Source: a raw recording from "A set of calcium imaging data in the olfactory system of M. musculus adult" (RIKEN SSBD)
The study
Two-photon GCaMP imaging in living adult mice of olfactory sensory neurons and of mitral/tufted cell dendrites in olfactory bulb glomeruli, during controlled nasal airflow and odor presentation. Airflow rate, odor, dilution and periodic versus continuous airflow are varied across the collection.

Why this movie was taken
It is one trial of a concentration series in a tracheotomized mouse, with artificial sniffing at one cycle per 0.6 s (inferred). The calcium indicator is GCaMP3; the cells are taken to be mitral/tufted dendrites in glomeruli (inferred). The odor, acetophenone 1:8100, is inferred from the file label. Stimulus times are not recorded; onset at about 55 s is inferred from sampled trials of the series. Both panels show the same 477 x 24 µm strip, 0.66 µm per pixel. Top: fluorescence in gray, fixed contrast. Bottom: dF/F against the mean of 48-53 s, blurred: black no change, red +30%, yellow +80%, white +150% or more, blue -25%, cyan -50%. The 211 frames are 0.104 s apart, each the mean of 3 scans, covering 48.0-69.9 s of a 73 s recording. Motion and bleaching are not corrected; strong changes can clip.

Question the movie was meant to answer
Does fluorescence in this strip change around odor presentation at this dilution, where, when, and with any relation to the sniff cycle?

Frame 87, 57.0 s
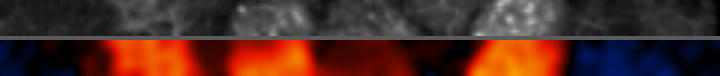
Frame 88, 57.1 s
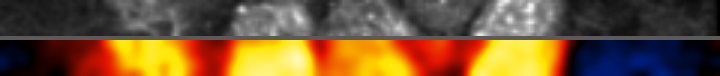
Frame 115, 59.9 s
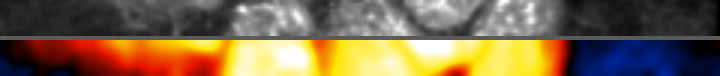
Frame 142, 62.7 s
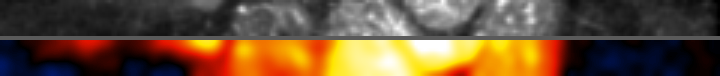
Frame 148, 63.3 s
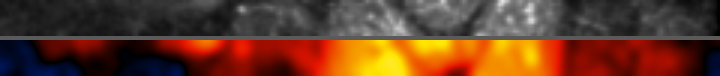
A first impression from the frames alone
The late rise starts in a different part of the glomerulus from the odor response. Seen: at odor onset (57.0 s) the side facing the central unit leads, and that lobe also holds its signal longest at 59.3-60.5 s. In the late rise (67.4-68.1 s) the curved rim and the side away from the central unit lead, while the upper part of the lobe near the central unit is still at or below rest; it joins by about 69.3 s. A small core is low both at 61.8 s and at 67.4-68.1 s. Inference: different dendrites within one glomerulus may carry the two events, for example sensory-driven mitral/tufted branches first and one external tufted cell's tuft later. Known: one glomerulus holds tufts of many mitral and tufted cells, so unequal activation is possible. A uniform rebound of the whole unit would not predict a changed map.

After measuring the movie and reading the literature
Late glomerulus rise begins in a dendrite-like rim
In one mouse olfactory-bulb glomerulus, in one trial, a slow brightening several seconds after the odor response began in a curved rim and reached the rest about half a second later, whereas the odor had lit all parts almost at once; which cells are responsible is untested.

This rests on one event, in one glomerulus, in one of two movies. Cell identity, focus and repetition could not be tested.

A glomerulus holds the tufts of many sister mitral and tufted cells that share one sensory input (established). The reader claimed that this unit's late brightening begins elsewhere than its odor response. The pixels agree. The odor lifts all measured regions to a quarter of peak within 0.03 s, under one frame, so the lobe's lead is amplitude only. After falling below rest, a thin curved rim and a lower-left part rise first, half-way by 67.9 s; core and lobe follow at 68.5-68.6 s and a bright spot at 68.9 s. Of 38 rim and lower-left pixels 36 pass half-rise before 68.2 s; of 58 in core, lobe and spot none do. When pixels are chosen on odd frames and measured on even ones, the spread in this unit is 0.40, against 0.16 or less in the other five segments here and 0.14 or less at 1:300.

Simple artefacts do not explain it. At equal mean brightness rim minus lobe is negative in odor onset and decay and about +0.3 early in the late rise, which no fixed indicator curve gives. Drift is at most 0.33 µm, and a shift, blur and gain model leaves the contrast. Averaging three scans is too brief to create a 0.6 s lag. A focus change is not measured directly, and two neighbouring units also change pattern.

Some results weaken the reading. The difference shrinks as the rise grows, and in raw dF the last late map resembles odor decay (r 0.71). In 9 of 9 resting sniff peaks the map resembles the late map more than the odor map, so the rim may simply be the part most active under weak drive. Resting coupling within the unit overlaps with that between units, so two abutting glomeruli (about 15%) remain possible, though the late-rising spot lies on the early side.

The best account, about 70%, is separable dendritic elements that share the odor drive and join the late rise in turn. That they are different cells is inferred; that the leader is an external tufted tuft is untested; whether activity spreads or starts independently is unknown.

At 1:300 the same unit has no late rise. The source paper was not available. The nearest paper opened reports timing differences of tens of milliseconds among sister tufted cells (PMC6597857). What remains new is one tuft-level example of a slow post-odor event with lags of 0.6-1 s. It deserves repeat trials and sparse labelling; it is not yet a general finding.

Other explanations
(a) Uniform rebound: rejected for this event by the half-rise times. <3%.
(b) Unequal undershoot under a uniform rise: the rim undershoots more, yet leads, also when measured from the trough. <5%.
(c) Static indicator nonlinearity, clipping, display scale: cannot reverse the sign of rim minus lobe at equal mean; the separately made colored panel shows the same order of rim, core, lobe, spot. <3%.
(d) Shift or focus: sideways <=0.33 µm; shift+blur+gain leaves the contrast; focus not measured directly, and G0 and G4 patterns change too. About 7%.
(e) Two abutting glomeruli or a neighbour's tuft: the spot sits on the early side but rises last, which a left/right split does not predict. Baseline coupling does not settle it: 0.65-0.84 within G1, but up to 0.70 with G2 and 0.67 with G0; at 1:300 0.33-0.51 within and up to 0.54 with G0. My earlier statement that coupling argued against this rival is withdrawn. About 15%.
(f) Not different carriers but different excitability: the rim responds most to weak resting drive and so appears first in any slow event. For: 9 of 9 resting peaks. Against: in weak decay and in the first odor frame the rim is below the lobe. Compatible with the main account; it removes the claim that the late carrier is special.

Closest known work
Nearest opened: PMC6597857 (keyword passages), two-photon imaging with artificial inhalation: sister superficial tufted cells of one glomerulus differ in onset latency (SD 45 ms) and time to peak. Same: diversity inside one glomerulus. New here: tuft-level map, a slow event seconds after odor, 0.6-1 s lags; n = 1.
PMC5890244 (keyword passages): sister M72 mitral/tufted cells diverge for most odors, share an early stereotyped burst for the strongest ligand. Similar logic; spikes in awake mice, first sniff.
PMC8059884 (keyword passages): slow, facilitating and suppressive glutamate signals on tufts, per glomerulus; no within-glomerulus map in passages read.
PMC8578712 (keyword passages): mitral/tufted glomeruli before and after drugs; no within-glomerulus map in passages read.
PMC3578271 (keyword passages): OFF responses in juxtaglomerular cell bodies.
PMC6397952 (abstract only): cells selective for concentration increase or decrease.

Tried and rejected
Coarse and fine registration: <=0.33 µm. Saturation: <=0.45% of gray pixels at odor peak, 0 late. Shift+blur+gain model: does not absorb the contrast. Undershoot as cause: rejected. Lobe leading odor onset in time: not supported. Core specially silent: rejected. Left/right two-glomerulus split: disfavoured only by the spot. Pre-odor event at 56.1 s as the same event: dF r 0.63 with late, 0.50 with onset, own reliability 0.62; undecided. Late sniff ripple at 1.67 Hz in rim, left-low and core, not in lobe or spot: weak, steep detrended rise.
Processing: 3-scan averaging (0.104 s) is too short to make a 0.6 s lag; blur in the lower panel would smear regions together, and I used the gray panel, itself lightly smoothed. The strip is a single thin plane, so out-of-plane parts of the tufts are unseen, and the excerpt cuts off the end of the rise.

